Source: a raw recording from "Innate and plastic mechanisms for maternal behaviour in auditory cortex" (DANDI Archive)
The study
Mouse pups away from the nest emit ultrasonic distress calls, and virgin females can learn to retrieve them while co-housed with a mother and litter. The authors imaged calcium in excitatory or inhibitory neurons of the auditory cortex of female mice during pure tones, recorded pup calls and calls morphed in tempo. 'Prototypical' calls have the most common interval between syllables.

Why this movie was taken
The collection was made to compare cortical responses to sounds across females with different pup experience. This is the right auditory cortex of a living, pup-experienced (co-housed) virgin female, C57BL/6, played prototypical pup calls; sound times are not stored. One grey panel: two-photon imaging of a calcium indicator (not named) in excitatory neurons; a cell brightens as calcium rises with firing. The clip covers 0 to 59.14 s, 232 frames about 0.26 s apart, from raw frames 260-493 of 1220. A running mean of 3 frames (0.8 s) and slight smoothing blunt fast changes. Contrast is fixed; motion and bleaching are not corrected. Scale is not recorded; the view may be rotated or mirrored.

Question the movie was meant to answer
How, if at all, does the activity of excitatory neurons in the auditory cortex of a pup-experienced female change while pup calls are played?

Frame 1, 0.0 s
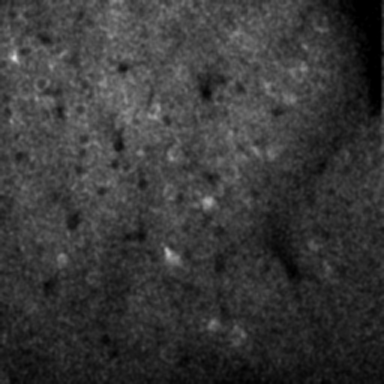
Excitatory neurons of the auditory cortex are sitting in a dense mesh of their own dendrites and axons, most of them at low indicator brightness, with only a few cell bodies standing out. That mesh, the neuropil, probably supplies most of the diffuse glow. Several somata appear as rings because the indicator fills the cytoplasm and is largely kept out of the nucleus. The small dark gaps are probably capillaries cut across or unlabelled cells, and the broad dark band is probably the shadow of a larger vessel nearer the surface.

In auditory cortex generally, sound reaches these cells through the thalamus and local recurrent connections, while inhibitory interneurons keep spiking sparse and brief. Spikes open voltage-gated calcium channels, so the indicator brightens quickly and fades over roughly a second. The experiment asks whether prototypical pup calls recruit particular cells in a female that has lived with a mother and litter.

A tapered, pyramid-like cell and a rounder neighbour are the brightest in the central area. They could be firing, or they could simply hold more indicator or resting calcium; one frame cannot separate these. This frame is therefore a reference, not evidence of a call response, and because sound times are missing, later brightening cannot be tied to a particular call.

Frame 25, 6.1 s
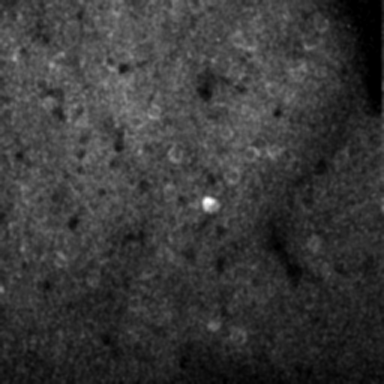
Several separated excitatory neurons raise their calcium together at about 2.0 to 2.6 s, against a surrounding network that stays near its starting level. The rounder central neuron more than doubles its brightness, and a soma at lower left, a small triangular body at far upper left and a spot at the far edge beyond the vessel shadow brighten in the same few frames. Shared input, from a call or from spontaneous activity, could make them fire within a fraction of a second. The group then separates: the central cell dims by about 5 s and brightens again at 6.1 s without the other two somata, probably through a further burst of its own.

The tapered cell does the opposite, fading to near the neuropil level by about 5 s. Its initial brightness was therefore probably the tail of a calcium transient rather than a high indicator load.

A soma beyond the vessel shadow brightens separately from about 3 s and fades by 5 to 6 s. A thin, beaded process, probably a dendrite or axon, lights up near 1.5 s and again near 3.8 s, so calcium can rise in a neurite without its soma in view. Activity is thus sparse, but not fully independent from cell to cell.

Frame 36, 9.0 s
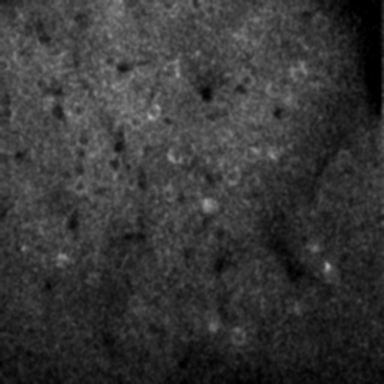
The central neuron is recovering from its burst while calcium rises briefly in other, scattered parts of the network. Its soma stays bright until about 6.7 s, then fades steadily to 9.0 s but remains above its neighbours, so pumps and exchangers are probably now outpacing calcium entry. This is slower than the roughly one-second fade I gave earlier. A few late spikes could prolong it, as could indicator inside the nucleus, since this cell lacks a dark centre.

Spots much smaller than a soma light up in turn: one to the left peaks near 7.2 s, one above the centre near 7.8 s, and one beyond the vessel shadow at 9.0 s. They are probably dendrites or axons crossing the plane. A soma at lower left also brightens from about 7.7 s, probably through firing, though slight depth shifts may contribute.

These staggered events, without a shared rise in neuropil, give no sign of a population-wide call response here.

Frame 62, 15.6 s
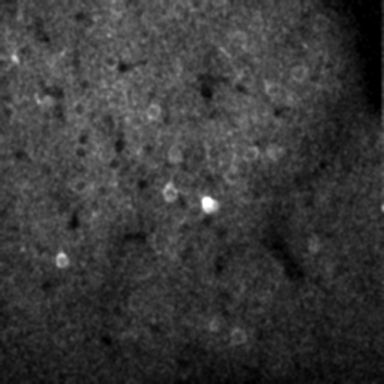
At least four separated excitatory structures raise their calcium almost together after several quiet seconds, the same ones that rose together near 2 s. The central neuron finishes recovering, fading nearly to neuropil level by about 11 to 13 s. From 15.4 s its calcium climbs steeply and by 15.6 s it has roughly doubled in brightness, probably through a strong new burst. The lower-left soma, the triangular upper-left body and the far-edge spot rise in step with it.

A ring-shaped neuron beside the central cell, called the pyramid-like cell from here on and distinct from the tapered cell seen at the start, brightens slightly earlier, from about 15.1 s. It may share some of the input, but its head start and smaller rise make it a looser partner.

Recurrence of the same members makes chance coincidence less likely and shared input, from a call or from spontaneous network activity, more likely. Most other somata barely change and the neuropil rises only slightly, so recruitment is sparse. Short neurite segments also light up separately, near 10.0, 12.0 and 14.8 s, before the somatic rise.

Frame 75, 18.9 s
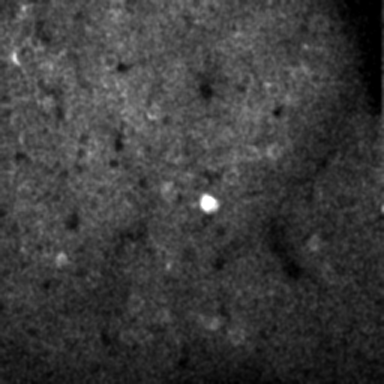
The central neuron holds high calcium while the cells that rose with it fall and partly fire again, so each member of the group follows its own course after a shared start. Its soma reaches the top of the display range by about 16.1 s and is still saturated at 18.9 s. Continued firing is the likeliest reason, with entry keeping pace with clearance, although slow indicator decay and clipped brightness could hide an early decline.

The pyramid-like neighbour fades from 15.6 s to near neuropil level by about 17 s. The lower-left soma dips at 16.6 s, peaks again at 17.4 s, then dims to 18.7 s, and the triangular body dips and recovers over the same period; both have probably received a second, weaker volley. Fixed rings and vessels stay in register, so focus does not explain these changes and the earlier case for coordinated activation stands.

A bead with a horizontal process at the upper-left edge brightens strongly at 17.4 s, as do a neurite segment near the top and a short diagonal process beside the central soma, probably one of its dendrites. The neuropil begins to brighten only in the last few frames, from about 18.4 s.

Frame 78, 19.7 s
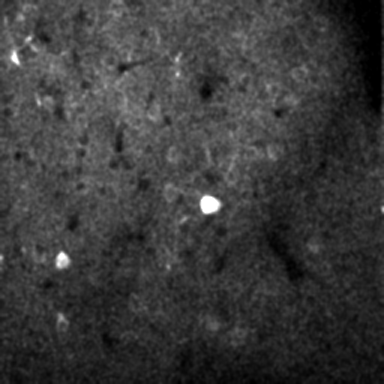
A broad wave of calcium passes through the neuropil while the group of active neurons fires again. The diffuse glow rises from about 18.4 s, peaks at 19.2 s roughly 8% above its level a second earlier and is already falling by 19.7 s. It is uneven, reaching nearly 20% around the lower-left neuron and only a few per cent on the opposite side, so it is not simply a change in illumination. In visual cortex, such coherent neuropil signals reflect mass activity of axons, dendrites and synapses (PMC5519560); here too many processes were probably driven together.

Somatic calcium follows within about half a second. The lower-left soma climbs steeply from 18.9 s to near saturation at 19.7 s, the triangular body and the far-edge spot rise in step, and the central soma stays saturated, so its own rise would be hidden. A second soma below the lower-left one, invisible before, lights up as a dark-centred ring with a short process, probably the base of a dendrite, so the wave also recruits a normally quiet cell.

Thin processes around the central soma brighten with it, probably its dendrites, and beaded neurites near the top flicker on. Fixed rings and the capillary stay as they were, so these are calcium signals rather than a new plane. A call or spontaneous activity could supply the drive.

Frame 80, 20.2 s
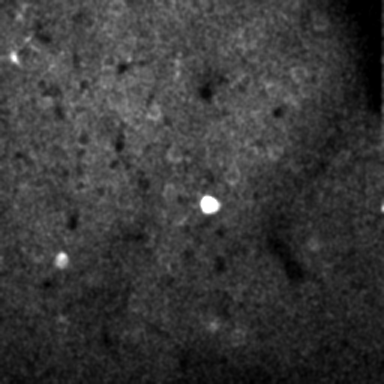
The network is recovering from the brief surge, as calcium clears fastest from the fine processes. The neuropil glow falls from about 4% above its earlier level at 19.7 s back to it by 20.2 s, and the thin processes around the central soma and the beaded neurites near the top dim with it. Their large surface for their volume probably lets pumps and exchangers empty them quickly.

Somata lag behind. The second lower-left soma fades from a ring to a faint smudge, and the lower-left neuron dims by about a quarter but still stands well above its neighbours. The triangular body is also dimming, while the far-edge spot peaks near 20.0 s. Each cell therefore carries a different calcium load after the shared drive.

The central neuron stays saturated, consistent with sustained high calcium, though clipping would hide an early fall. The capillary and fixed rings do not change, so a shift in depth is not needed to explain the dimming, and no further somata join in.

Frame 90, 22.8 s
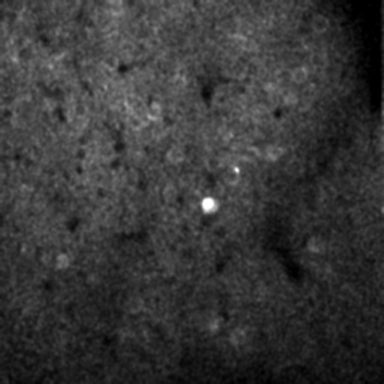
Calcium is now being cleared from the active neurons faster than it enters. The central neuron's saturated core shrinks from 20.2 to 22.8 s and a grey rim appears, so its long burst has probably ended or weakened, though the clipped core hides the full size of the fall.

The lower-left neuron fades over the same period, quickly at first, from well above its neighbours to a faint ring little brighter than neuropil. Because its ring is visible while dim, simple defocus is a poor explanation, and its earlier brightness was largely calcium. The triangular body and the far-edge spot fade alongside, so the whole group is emptying together.

As they recover, a different neuron fires: a soma beyond the vessel shadow, quiet since about 9 s, brightens at 20.7 s and fades by 22.8 s. A thin process below the central cell lights up around 21.5 to 22.3 s and is gone by 22.8 s, and a spot brightens at the edge of a dim ring-shaped soma just above it from 22.3 s, perhaps a local dendritic signal or another cell's neurite. The neuropil stays near its resting level.

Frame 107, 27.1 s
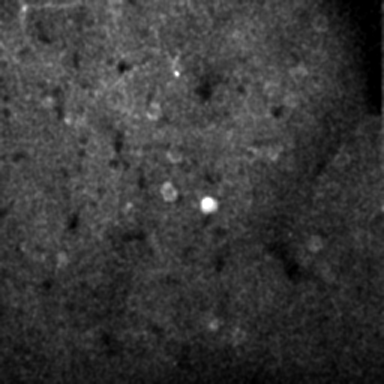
The central neuron probably fires again before its earlier calcium load has cleared, and part of its group fires with it. Its grey rim persists at 23.6 s, but the saturated core expands by 24.3 s and stays large until about 26.4 s, shrinking slightly by 27.1 s. The apparent end of its burst was therefore only a pause or lull.

The lower-left neuron and the far-edge spot also brighten between 23.3 and 24.3 s, and the lower-left cell then fades to a faint soma by 27.1 s. The triangular body, which joined the earlier group rises, stays dark this time. Shared input, whether from calls or spontaneous activity, therefore seems to reach changing subsets of these cells.

Between 26.4 and 27.1 s, the ring-shaped, pyramid-like neuron beside the central one emerges sharply from neuropil level. Nearby rings barely change, so new calcium entry is the likely reason.

A forked, beaded neurite beside the upper capillary lights up at 24.3 s, vanishes, and returns at 27.1 s, as expected of a dendrite or axon that is repeatedly active. The neuropil rises only slightly, by a few per cent near 26.6 s.

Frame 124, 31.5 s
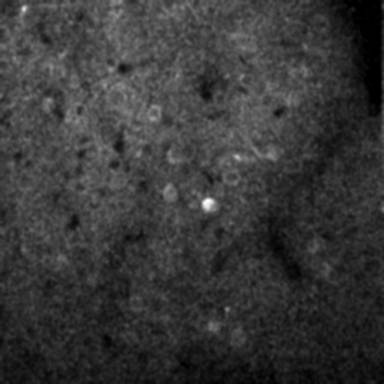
The pyramid-like neuron fires a distinct burst and recovers while the central cell slowly declines, so the two are not being driven together here. Its soma jumps from moderate brightness at 27.1 s to near saturation at 27.9 to 28.2 s, with a bright tapering process, probably a proximal dendrite that also carries raised calcium. It then fades steadily, regaining its dark nucleus, losing most of the process by about 30 s and becoming a faint soma by 31.5 s.

The central neuron dims only partly and keeps a bright core at 31.5 s. Because its neighbour clears within a few seconds, general indicator kinetics alone probably do not explain that persistence. Continued firing, a larger calcium load or indicator in its nucleus could.

The forked neurite by the capillary peaks at about 27.4 s and the bead at the upper-left edge at 27.6 s, close to the start of the soma's burst, then both fade over one to two seconds, with the fork flickering again near 29.7 s. They could share an input with the pyramid-like cell, or merely coincide with it. A separate neurite spot stands out from 31.5 s. Neuropil shows no shared rise.

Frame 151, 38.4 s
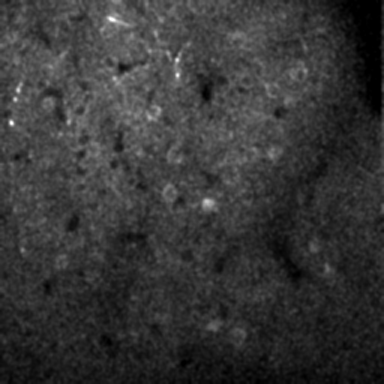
Beaded neurites across the upper left become active one after another by 38.4 s, probably because separate neurons fire within half a second of each other. A tapering segment near the top starts first, at about 37.6 s, a row of beads further left follows at 37.9 s, and the forked process by the capillary starts at 38.1 s and is still rising at 38.4 s. None stood out at 37.4 s. The beads could be axonal boutons or dendritic swellings, and their staggered starts argue against a single parent cell. No soma brightens strongly with them, so their parents probably lie outside the plane.

A small soma or thick dendrite beyond the vessel shadow, the structure that flashed near 9 s, brightens strongly at 35.6 s, then fades to a faint spot by 38.4 s, as expected from a brief burst. The bead at the upper-left edge has its own transient at 32.0 s.

The central neuron's calcium falls overall, interrupted by rises near 33 s and 36.9 s that are probably small new bursts. Its pyramid-like neighbour shows only a weak rise about a second after the second of these. Neuropil shows no broad rise.

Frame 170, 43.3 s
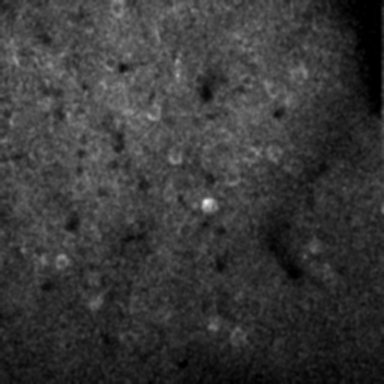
The calcium rise in the upper-left neurites is brief. The tapering segment and the left row of beads have nearly gone by 39.2 s, while the forked process peaks at about 38.7 s, keeps two bright beads until 39.4 s and is faint by about 40 s. Thin neurites can clear calcium quickly because they have a large surface for their volume, and their separate time courses fit several neurons rather than one.

The central neuron fires weakly twice. Its soma dims until 41.0 s, jumps at 41.7 s, dips by 43.0 s and is rising again at 43.3 s. The pyramid-like neighbour stays near neuropil level throughout, so the two are not activated together.

The second rise is shared more widely. The lower-left neuron sharpens into a brighter ring at 43.3 s, the triangular upper-left body begins to brighten in the same frames, a small soma next to the lower-left cell emerges, and another one nearby with a short process is already bright from about 43.0 s. Members of the group seen before are therefore probably firing together again, though more weakly than at 19.7 s. Fixed rings and vessels do not shift with these changes. Neuropil shows no clear surge yet.

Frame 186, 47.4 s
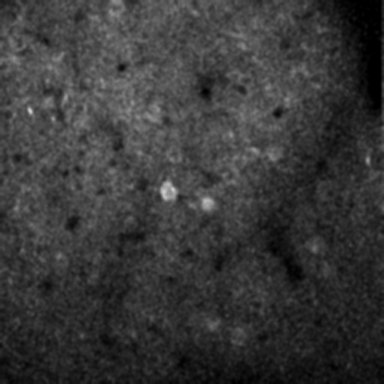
A second broad wave of calcium crosses the neuropil near 44.3 s, and three seconds later the pyramid-like neuron fires alone. The diffuse glow rises from about 43.8 s, peaks at 44.3 s roughly 8% above its earlier level and is nearly gone by 45 s. It reaches across the whole field, so axons and dendrites of many neurons probably received common drive, from a call or from spontaneous activity; a brief change in excitation light is less likely, because the rise differs several-fold between regions.

The central, lower-left and triangular members of the earlier group peak slightly before it, at 43.8 s, and then dim while the neuropil is still brightening. The wave is therefore not just light spilling from those cells. The central neuron falls by 45.3 s and recovers only partly by 46.1 to 46.6 s.

The pyramid-like soma is a faint outline from 44.0 to 46.9 s, then jumps to become the brightest cell in view by 47.4 s. The central neuron does not rise with it, so these two still appear to fire independently. The beaded neurite near the capillary flashes at about 45.8 s, and small neurite spots at far left and beyond the vessel shadow appear at 47.4 s.

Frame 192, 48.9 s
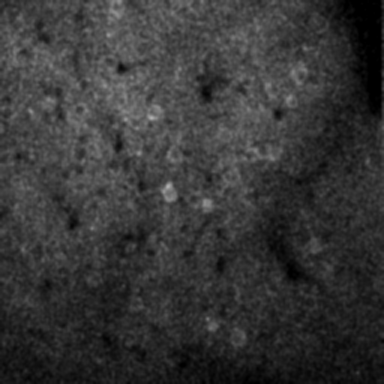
The pyramid-like neuron completes a brief burst, and separate neurites rise and fall almost in step with it. Its soma, still climbing at 47.4 s, peaks at 47.6 to 47.9 s with a dark nucleus, and a faint process extends from its tip, probably a proximal dendrite. It then dims steadily through 48.9 s, as calcium clearance overtakes entry.

Three neurite segments at far left and one beyond the vessel shadow brighten with it, all peaking at 47.9 s, stay bright to about 48.1 s and nearly vanish by 48.9 s. They probably belong to other neurons sharing its input; this cell's own axon is less likely, because none of them lit up during its equally strong burst near 28 s. The 0.8 s averaging hides their exact order. A call could supply that input, but so could spontaneous activity.

The central neuron instead keeps losing calcium. Slight tissue movement near 47.4 s may blur some dim rings for a moment, but it cannot explain a doubling or more of brightness in most of these separated structures. The neuropil shows no clear shared surge.

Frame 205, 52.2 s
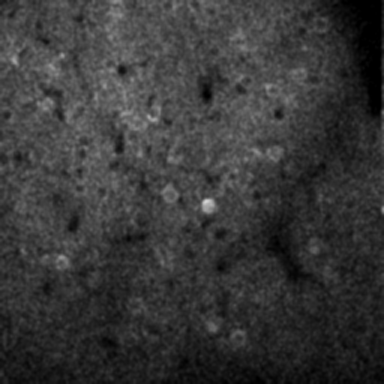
The central neuron fires again just as its pyramid-like neighbour finishes clearing calcium, so the two remain out of step. The central soma stays moderate to dim through 52.0 s, then becomes the brightest cell in view by 52.2 s, as expected if a burst opens calcium channels faster than pumps can respond.

The pyramid-like cell's decline is interrupted at 49.4 to 49.9 s, when its soma and short taper are slightly brighter than at 48.9 s, before it fades to a faint outline by 52.0 s. I called its burst complete too early; a few late spikes probably prolonged it.

At lower left, a small neurite spot peaks near 51.2 s. The lower-left neuron beside it emerges as a ring by 52.2 s, and the triangular upper-left body and the far-edge spot also begin to brighten then. These are the cells that rose with the central neuron before, so this is probably the start of another shared activation, driven by a call or by spontaneous activity. Neuropil shows no clear surge yet.

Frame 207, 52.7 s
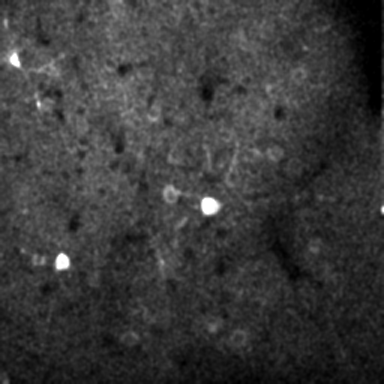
Several separated excitatory neurons raise their calcium almost together, the strongest coordinated activation so far and the same group that rose near 2, 15.6, 19.7 and 43.8 s. The central and lower-left somata climb from 52.2 s to saturation by 52.7 s; the latter is still a bright ring at 52.5 s, before clipped brightness hides its dark nucleus. The triangular body at far upper left, probably a pyramidal soma, and the spot at the far edge beyond the vessel shadow brighten in step. Such repetition makes shared input or mutual connections likelier than chance, whether a call or spontaneous activity supplies the drive.

A thin forked process now seems to run from the triangular body, probably its dendrite. Thin processes above and below the central soma light up in the same places as near 19.7 s, so they are probably dendrites of the active cells carrying calcium.

The pyramid-like cell brightens more weakly, with a process running toward the central cell, and small somata beside the lower-left neuron also appear. The neuropil rises by only about 4% overall and up to about 10% near the active cells, so recruitment stays sparse.

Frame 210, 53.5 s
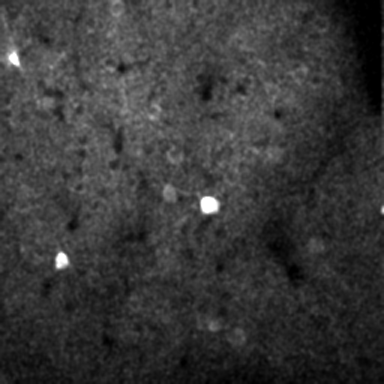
The neurons that rose together are still loaded with calcium, but they begin to diverge within a second. The central soma remains saturated throughout and the triangular upper-left body stays at its peak, through continued firing or slow clearance. The lower-left soma's saturated core shrinks slightly by 53.5 s, and the spot at the far edge has already lost over a third of its rise, so it probably received a smaller load or stopped firing sooner.

Fine processes empty first. The dendrite-like processes around the central soma, the fork beside the triangular body and the small ring beside the lower-left cell all fade together from about 53.0 s, while the large somata stay bright. This fits faster calcium clearance in thin structures, with their large surface for their volume. The pyramid-like cell also dims after its weak rise, losing its process toward the central cell.

The fixed rings and vessels do not change with this fading, so it is better read as recovery than as movement of the plane. The neuropil is settling back too, and no other somata join in, leaving recruitment sparse.

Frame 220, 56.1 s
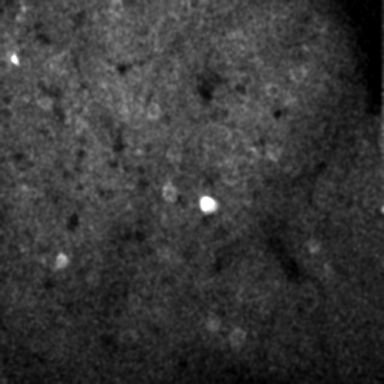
The group that rose together is now coming apart, as each neuron clears calcium at its own pace. The lower-left cell recovers early: its saturated core breaks into a bright ring by 54.8 s, then dims to a modest soma by 56.1 s. Its dark nucleus shows while brightness falls, so real calcium clearance is likelier than defocus. The far-edge spot falls in parallel and is down to about a quarter of its rise by 56 s. The triangular upper-left body dims by 54.3 s, regains its peak at 55.0 s and only then declines, so it probably fired again on its own. The central soma stays saturated, so it probably received a larger calcium load or kept firing. A shared trigger could thus have started the event without setting its duration.

The bead with a thin horizontal process at the upper-left edge flares at 54.0 to 54.5 s and largely fades by 55.6 s. It has flared before at other times than the group, so it probably belongs to a separately active neuron. The pyramid-like cell keeps a dim ring without a clear burst, and the neuropil does not surge.

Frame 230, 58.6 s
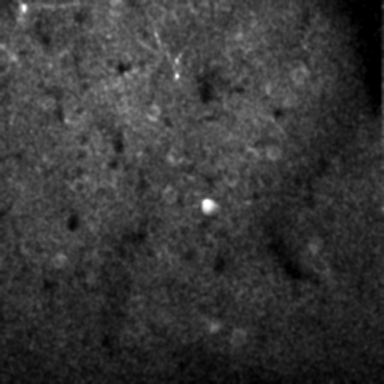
The neurons from the group activation have now largely cleared their calcium, and a separate set of neurites becomes active. The lower-left soma fades to a faint outline and the triangular upper-left body shrinks steadily and is lost by 58.6 s. The far-edge spot rebounds near 57.1 s, probably with a few extra spikes, before it nearly disappears. The central neuron is the last to recover: its saturated core shrinks from about 57.9 s and a grey rim spreads by 58.6 s, so clearance is probably overtaking entry at last. The pyramid-like cell brightens weakly with a short taper near 56.6 s, probably from a few spikes, then sinks toward neuropil level.

Between 58.1 and 58.6 s the forked neurite beside the capillary lights up again with two bright beads, together with the upper-left bead and its horizontal process. Neighbouring rings and vessels stay unchanged, which favours a brief calcium transient. Both sites also peaked almost together near 27.5 s, so they may share an input or, less probably, a parent cell. The group's somata are falling at this moment, so these neurites do not follow them. The neuropil does not surge.

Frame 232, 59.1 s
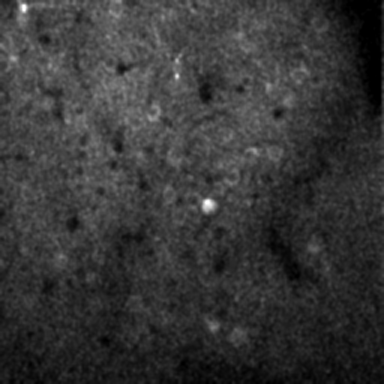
Calcium keeps falling in the central neuron, the last member of the group activation still bright, while the neurite transient also starts to fade. The central soma's saturated core contracts at each step from 58.6 to 59.1 s and leaves a rounder, greyer cell, so its burst has probably ended, although it remains the brightest soma.

The forked process loses its long upper segment by 59.1 s, but its two beads persist more dimly. The upper-left bead stays bright as its horizontal process fades. Thin shafts may clear calcium faster than swellings, which hold more of it for their surface. Fixed landmarks stay in register, so clearance is the better explanation.

Across the clip, a few neurons fire repeatedly. Four of them, the central and lower-left cells, the triangular body and the far-edge spot, rise together again and again, and two brief waves of neuropil calcium, near 19 and 44 s, accompany that activity. Activity is therefore sparse but structured. Without sound times, pup calls cannot be separated from spontaneous activity as its cause.

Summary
In auditory cortex generally, sound reaches excitatory neurons through the thalamus and local circuits, while inhibition keeps firing sparse; in awake rats, sounds drive strong firing in fewer than 5% of neurons at any instant (PMC2214813). Spikes admit calcium, which pumps and exchangers then clear. Here a few cells fired repeatedly among mostly quiet neighbours. The rounder central neuron was most active, with high calcium from about 2 to 8 s, from 15.4 s to about 34 s with a dip near 23 s, and from 52.2 s to the end. The pyramid-like neighbour burst separately, peaking near 28.2 s and 47.9 s; the tapered cell bright at 0 s is a different neuron, which fades by 5 s and does not return strongly.

The central and lower-left somata, a triangular upper-left body and a far-edge spot rose together near 2.3, 15.6, 19.5, 43.5 and, most strongly, 52.5 s, then recovered at different rates. The neuropil brightened briefly by about 8% near 19.2 s and 44.3 s, each time for a second or so, and more weakly near 52.7 s. Fixed rings and vessels stayed in register, so shifts in depth explain little of this.

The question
The movie answers this only in part. It shows that excitatory activity changes in this female: a small group of neurons fires together several times, two broader waves pass through the neuropil, and most somata stay quiet throughout.

It does not show whether calls caused any of this. No sound times are stored, so evoked and spontaneous firing look alike, and in auditory cortex sounds can evoke patterns that resemble spontaneous ones (PMC8186908). There is no silent period or inexperienced female for comparison. Neuropil rises of similar or larger size occur in another experienced female played the same type of calls, and in this female played tempo-morphed calls, so they are not special to this clip.

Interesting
The four structures behave as a recurring ensemble. Their rises are correlated (mean 0.77) far beyond what time-shifted traces give (below 0.3), even without the strongest event (0.61). In another recording of the same field, with tempo-morphed calls, the central and lower-left somata again rise together, while the other two show no comparable events. I am fairly sure of the recurrence, unsure whether calls drive it. Aligning to sound times, and silent trials, would tell.

The neuropil wave peaks about half a second before the somata at 19 s but half a second after them at 44 s, so it is not simply their own light. In visual cortex such coherent signals reflect mass axonal, dendritic and synaptic activity (PMC5519560). Movement or arousal could also drive it; video of the animal would help.

The forked neurite near the capillary lit up repeatedly, for example at 1.5, 12.0, 27.4, 38.7 and 58.9 s, independently of the ensemble. It probably belongs to an out-of-plane neuron. Volumetric imaging could trace it.

The central soma stays filled, lacking the dark nucleus of its ring-shaped neighbours, and clears slowly. Nuclear indicator, which accompanies abnormal calcium activity in mouse cortex (PMC9699699), could prolong its signals. Sustained firing is an alternative: in mice trained on a sound, a sparse set of auditory neurons answers it with prolonged bursts (PMC7459331). I am unsure. A depth stack and simultaneous electrical recording would distinguish them.

